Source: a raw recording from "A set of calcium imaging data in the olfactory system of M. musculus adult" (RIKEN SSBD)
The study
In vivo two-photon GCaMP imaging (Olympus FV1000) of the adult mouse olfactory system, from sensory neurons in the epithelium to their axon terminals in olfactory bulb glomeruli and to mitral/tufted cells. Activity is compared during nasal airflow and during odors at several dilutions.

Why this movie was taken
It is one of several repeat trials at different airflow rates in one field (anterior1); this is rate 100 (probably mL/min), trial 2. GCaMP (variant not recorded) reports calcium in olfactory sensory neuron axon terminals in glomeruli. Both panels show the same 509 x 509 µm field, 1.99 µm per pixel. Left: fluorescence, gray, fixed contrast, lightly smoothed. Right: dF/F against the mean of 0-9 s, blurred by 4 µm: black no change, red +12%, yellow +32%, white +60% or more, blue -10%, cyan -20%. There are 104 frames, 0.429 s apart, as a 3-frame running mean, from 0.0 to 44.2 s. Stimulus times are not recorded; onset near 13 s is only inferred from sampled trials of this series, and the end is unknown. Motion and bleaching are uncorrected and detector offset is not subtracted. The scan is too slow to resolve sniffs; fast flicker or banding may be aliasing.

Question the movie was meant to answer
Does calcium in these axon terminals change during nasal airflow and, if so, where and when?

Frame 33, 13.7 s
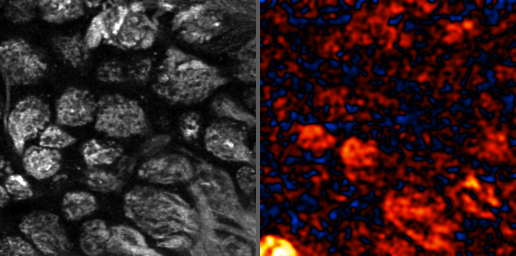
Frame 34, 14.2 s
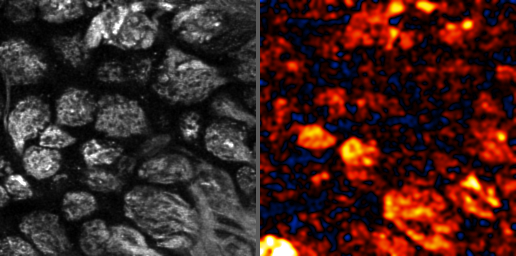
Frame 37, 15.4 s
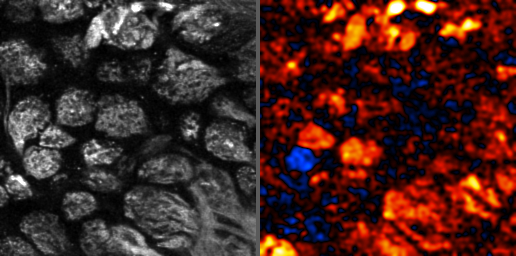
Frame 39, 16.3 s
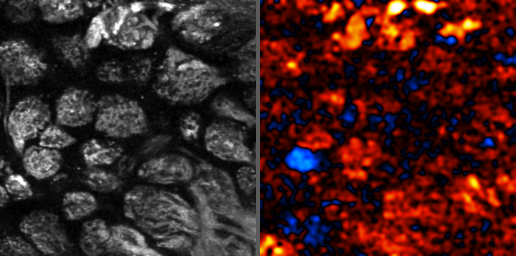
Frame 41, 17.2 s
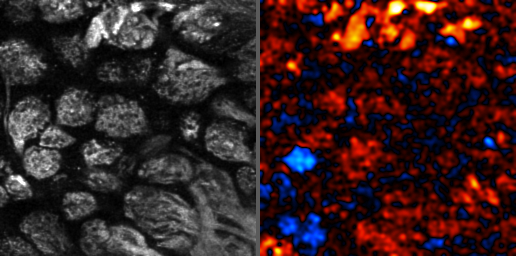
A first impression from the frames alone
The same terminals switch from +30% to -25% and are the last to recover. Seen: this glomerulus rises with the others at 13.7-14.2 s, crosses below rest by about 17 s, keeps sinking until about 24.5 s, and returns near rest only by about 32 s. The striated glomerulus just above shows a similar burst without a comparable undershoot. Inference: its neurons may combine fast excitation with strong adaptation of tonic firing, an afterhyperpolarisation, or intraglomerular GABA-B/D2 feedback. It is a better candidate for feedback inhibition than the purely suppressed glomerulus. The loss is focal, so a shift of a bright structure must be excluded.

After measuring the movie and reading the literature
One glomerulus brightens briefly, then dims during airflow
In one patch of smell-nerve endings, gentle airflow through the nose caused a two-second rise in calcium and then a dip below rest that outlasted it by many seconds in all five gentle-flow recordings, whereas in the single strong-flow recording the patch stayed bright and then dipped only slightly; the cause is untested.

Olfactory sensory neurons respond to air movement as well as odour, and their terminals hold resting calcium. The first reader saw one small glomerulus pass from a burst to a deep, slow loss and suspected feedback inhibition or adaptation.

What could not be tested comes first: there is no drug, spike, breathing or stimulus record, and only one strong-flow movie was opened. The cause is untested.

The observation holds. Beneath the striated glomerulus, fluorescence rises about 30% at 14.2 s, crosses rest at 17.2 s, reaches about -25% at 24.5 s and is 80% recovered by 31.3 s. The same course appears in 5 of 5 low-flow movies. Movement is at most 0.2 px, and changing the assumed gamma and offset alters the size but not the sign. A smaller spot at (231,146) behaves alike. 'Last to recover' is only roughly true.

Whether the same axons carry both phases is unsettled. Nearly nine in ten pixels show both, as does the brightest core in all five low-flow movies. Yet the loss follows resting brightness, the rise is almost uniform, their maps are uncorrelated, and a dim lobe rises with little loss. Intermingled axons or overlap in depth remain possible.

Self-driven feedback fares worse than the first reader hoped but is not excluded. At rate 300 the oval stays +50-60% for about ten seconds; afterwards it is at rest, or 5% below its neighbours once field drift is removed, against 13-21% below in low flow. Feedback models, saturating ones included, predict -45% or worse there. They do, however, fit low flow as well as or better than my preferred account, which itself misses the strong-flow plateau (21 against 45%) and after-dip (-19 against -5%). I still prefer a brief onset excitation plus a loss of resting calcium lasting about as long as the flow, because recovery begins near 24 s, when the strong-flow response collapses, as in three purely suppressed glomeruli. My confidence is about one half.

Clean-air suppression of sensory terminals is known: 3 of 72 glomeruli in PMC6597857, ascribed to washout of the animal's own nasal odour. Left as new are the burst-then-loss sequence and the change of sign with flow, the latter resting on one strong-flow movie. Two airflow papers and the probable source could not be opened, and the source's Figure 1D probably plots these trials. This is a reproducible new case of a known kind, from one field. Decisive checks are more rate-300 trials, intermediate rates, imaging of cell bodies in the epithelium, and purified air.

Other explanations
1. Burst-driven afterhyperpolarisation, adaptation or self-feedback through GABA-B/D2 (first reader). For: loss follows the burst in the same oval; the model fits rate 100 as well or better (R2 0.66-0.70) and 50_1 better than the favoured account (0.66 against 0.53). A small relative dip does follow the 300 response. Against: the fitted model predicts -45 to -149% after the 300 response even with saturating drive, observed -5%; glomeruli with equal or larger bursts (striated; 97,152) show no such dip. Feedback that recovers faster than the models allow, or a bound on how low calcium can go, is not excluded. About 20%.
2. Two interleaved or axially overlapping axon populations, one bursting, one tonic and suppressed. For: uncorrelated rise and loss maps, uniform rise, right lobe rising without loss. Against: 88% of pixels carry both; brightest core does so in 5 of 5 low-flow movies; spot at (231,146) has both scaling with brightness. About 27%.
3. Motion, focus, bleaching, haemodynamics, display processing: at most 0.2 px shifts, stable texture, focal, recovers, repeats. Under 3%.
4. Inhibition from other glomeruli onto these terminals: untestable here; one possible cause of the sustained loss.

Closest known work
Nearest opened: PMC6597857. Mouse OSN terminals with GCaMP6f under artificial inhalation; clean-air inhalation suppressed 3 of 72 OSN glomeruli and excited 1 of 72; called a first report and ascribed to endogenous nasal odour being washed away. Same: airflow without odour lowers calcium in a few OSN glomeruli. Left as new: burst then loss in one glomerulus, and a sustained response whose sign differs between low and high flow.
PMC3027679 (opened): rat mitral/tufted patterns under different nasal flow rates; output neurons, not terminals.
PMC7335155 (opened): mixture antagonism in OSN terminals; names GABA-B/D2 as an alternative; odours, not airflow.
PMC12506969 (opened): mice discriminate airflow; inhibitory interneurons imaged.
PMC4585128 (opened): habituation of glomerular input after 30 s odour; no match for undershoot terms.
PMC3621990 (not opened): opponent signalling in dissociated rat receptor neurons.
PMC6596515 and PMC4299258 (airflow patterns in the bulb; OSN mechanosensitivity) are not in the open collection, so not excluded.

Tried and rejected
- Motion of a bright structure: rejected.
- Simple bleed from the striated neighbour: rejected by counts and ring subtraction; axial overlap stays open.
- Burst-driven feedback: fits low flow, fails at 300 with and without saturating drive; other forms open.
- My own first claim of no dip after rate 300: withdrawn; -5 to -6% relative to reference glomeruli.
- Chance: of 1967 random same-sized ROIs below y=55, 31 met rise >15% and loss <-10%, all around this oval or near (231,146).
- Display processing: with gamma exponent 0.8 or 1 and offset 0-20, the burst stays +19 to +43% and the 20-23.5 s loss -13 to -31% in the five low-flow movies. Size depends on these choices, sign does not. Single optical plane, so no projection; the 3-frame mean (1.3 s) cannot make a loss lasting about 10 s, nor can trial averaging, as single trials show it.
- Burst size versus undershoot across five similar trials: too little range, not used.
- Top of field (y<50): fragmented signals, not used.

